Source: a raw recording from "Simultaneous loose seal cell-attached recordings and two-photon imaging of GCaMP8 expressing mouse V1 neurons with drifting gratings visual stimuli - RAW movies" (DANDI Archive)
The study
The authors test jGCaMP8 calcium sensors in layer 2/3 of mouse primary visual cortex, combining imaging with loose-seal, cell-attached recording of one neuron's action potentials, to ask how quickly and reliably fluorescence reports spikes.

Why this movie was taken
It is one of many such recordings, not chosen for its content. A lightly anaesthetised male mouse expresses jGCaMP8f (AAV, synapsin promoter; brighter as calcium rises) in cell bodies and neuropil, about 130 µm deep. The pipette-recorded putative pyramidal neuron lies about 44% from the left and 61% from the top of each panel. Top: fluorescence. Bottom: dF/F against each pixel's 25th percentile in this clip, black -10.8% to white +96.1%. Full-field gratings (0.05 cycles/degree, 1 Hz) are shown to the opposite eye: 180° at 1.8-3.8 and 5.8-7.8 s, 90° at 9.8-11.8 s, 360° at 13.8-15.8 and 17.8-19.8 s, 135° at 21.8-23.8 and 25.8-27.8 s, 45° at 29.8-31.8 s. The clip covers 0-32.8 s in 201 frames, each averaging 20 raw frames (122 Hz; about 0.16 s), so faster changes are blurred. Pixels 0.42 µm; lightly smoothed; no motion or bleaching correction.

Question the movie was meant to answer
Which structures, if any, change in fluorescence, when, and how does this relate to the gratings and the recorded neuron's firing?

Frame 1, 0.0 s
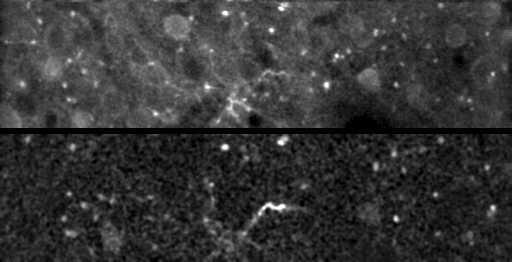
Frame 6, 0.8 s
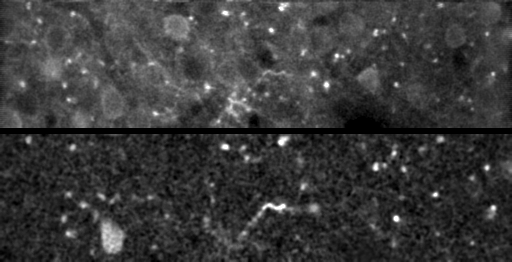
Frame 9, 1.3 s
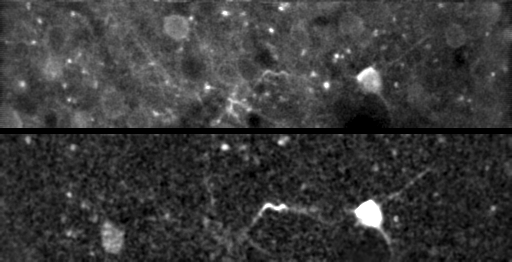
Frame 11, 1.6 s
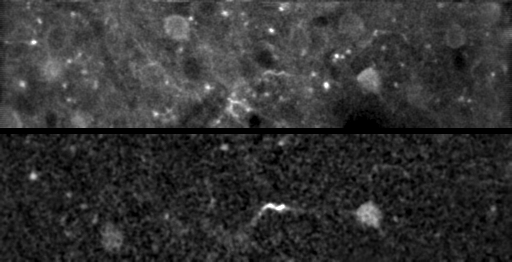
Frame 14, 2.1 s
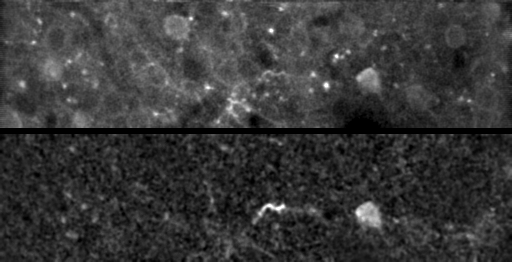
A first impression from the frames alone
One set of boutons fires in episodes about half a minute apart and is silent through nearly all gratings between. Frames: in the left-hand close-up, about eight puncta seen at 0.0-1.3 s reappear at the same positions, weakly at 29.8 s and strongly at 32.1-32.3 s; nearly all are absent from about 2.8 to 28 s. Surrounding neuropil barely rises and fixed structures do not dim, so a focus shift is unlikely. Established: one spike invades many boutons of an axon almost synchronously. Inference: they belong to one locally branching axon, or a few synchronous ones, gated by a slow state rather than by gratings. So many active sites in one thin optical section suggests a dense local arbor, perhaps an interneuron's, since local AAV mainly labels nearby cells.

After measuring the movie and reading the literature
Synchronised bouton bursts split into two neighbouring sets
In one recording from a lightly anaesthetised mouse's visual cortex, 30 tiny fixed spots, probably nerve-fibre release sites, lit up together in two strong bursts half a minute apart, but left-hand and right-hand spots differed in weaker bursts, so at least two nerve fibres firing in concert fit better than one.

What cannot be tested comes first: no axon was traced, no cell type was marked, no brain state was recorded, and the full-rate frames were not available. Everything below comes from one 32.8 s clip; none of five other movies has a comparable episode.

The observation holds. Small fixed spots light up together between 0 and 1.3 s, nearly all fall silent, and most return at 32.1-32.3 s. Thirty of the 36 sites active first return in the second episode, and the match between maps vanishes if one is moved ten pixels. Displacement is half a pixel or less and control sites stay flat. Averaging to 0.16 s may exaggerate synchrony but cannot make the same sites recur.

Two details need correcting. The spots fill the whole field, and the gap holds a train at 28.9-30.0 s and weaker events at 17.0 and 21.3-21.8 s. 'Half a minute' is one interval, with the first episode cut off.

The reader offered one axon or a few synchronous ones. The pixels favour the latter. Late in the 28.9-30.0 s train, 14 of 17 left sites step up against 2 of 13 right sites; at 21.3-21.8 s, 2 of 17 left sites rise against 12 of 13 right ones. Allowing for the choice of boundary gives p=0.001 for each, and a boundary fixed on the first contrast separates the second (p=0.0005). One shared signal saturating differently on each side does not produce both.

Several measurements go the other way. The event at 17.0 s does not follow that boundary (p=0.39), the best boundary moves between events, and one left site behaves like the right set. Within each half the two contrasts are unrelated. Neither set is perfectly uniform, so there may be more than two axons, and branch-wise conduction failure in one axon remains possible.

That the spots are boutons, and that the axons are interneurons', is inference. The pipette neuron was silent and neither soma examined fits. Gating is open: outside the first episode 21 active frames fell in grey and 8 in gratings, with p between 0.05 and 0.14; slow-state gating is untested.

The source passages I read do not report this. Closest is the shared activity of chandelier cells in V1 (PMC8758143), alongside synchronised PV and VIP cells and co-active neurogliaform cells, all seen in somata. What remains new is modest: a bouton-level case with two adjoining sets in one field.

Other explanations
(1) One axon, about 0.2: for, 30 of 36 sites recur and random halves agree at r 0.95-0.99; against, 14/17 vs 2/13 and 2/17 vs 12/13. Whole-branch conduction failure or branch-wide modulation would rescue it and was not testable. (2) Population up-state recruiting many unrelated axons, about 0.15: for, somata and neuropil are active around the episodes and neither set is fully rank 1; against, the same discrete sites recur, and high-passed neuropil correlates only 0.32 with them, 0.21 outside episodes. It may still be the trigger. (3) Long-range or neuromodulatory axons, about 0.1: not excluded; local AAV makes it less likely. (4) Focus, motion, bleaching, scanner, below 0.02 for the episodes. (5) Spines of one dendrite, about 0.03: no shaft, sites over 195 um. (6) Grating gating: outside episode 1, 21 grey and 8 grating active frames, but shift tests p=0.05 (amplitude) and 0.14 (binary) with few events: open. Slow-state gating: untested. (7) A visible soma as source: of two examined closely, the right one fires after episode 1 began and the far-left one not in episode 1.

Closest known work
Nearest: PMC8758143 (opened): chandelier cells in mouse V1 L2/3 share seconds-long bouts under uniform luminance, linked to pupil; ChC-ChC r 0.49, PV-PV 0.34. Same: co-active upper-layer bouts lasting about a second. Differs: awake, somata, identified cells. PMC10963032 (opened): V1 chandelier cells highly correlated but visually driven by gratings, unlike here. PMC6557841 (opened): PV and VIP cells in superficial V1 strongly synchronised; somata. PMC8360660 (opened): neurogliaform cells have dense boutons, putative ones co-active in anaesthetised rat L1; somata, evoked. PMC12488484 (abstract only): boutons on the same axonal branches can diverge, a caution against equating activity group with axon. PMC10238096 (abstract only): state-tracking cholinergic and noradrenergic axons, a rival source. Left as new: bouton-level co-bursting with two adjoining sets that part company in weak events, in one field.

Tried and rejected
Motion, focus and repeated frames. A single shared time course. Visible somata as sources. k-means grouping, p=0.06 held out, replaced by position with permutation and held-out tests. Frame 105 as support for the split: fails at the held-out boundary. Grey-only firing: suggestive only. A check returned nothing, replaced by a check. High counts in rec_15986835: displacement. PROCESSING: averaging 20 raw frames makes anything within 0.16 s look synchronous, so synchrony holds only at that scale; it cannot make the same sites recur or left and right differ over several frames. The sub-pixel smoothing cannot link sites tens of um apart. The per-pixel baseline sets amplitude, not timing. Traces came from the fluorescence panel with gamma undone; its 8-bit fixed contrast may clip the brightest puncta. The excerpt is 4,020 of 19,520 raw frames, so no recurrence rate or period can be given.

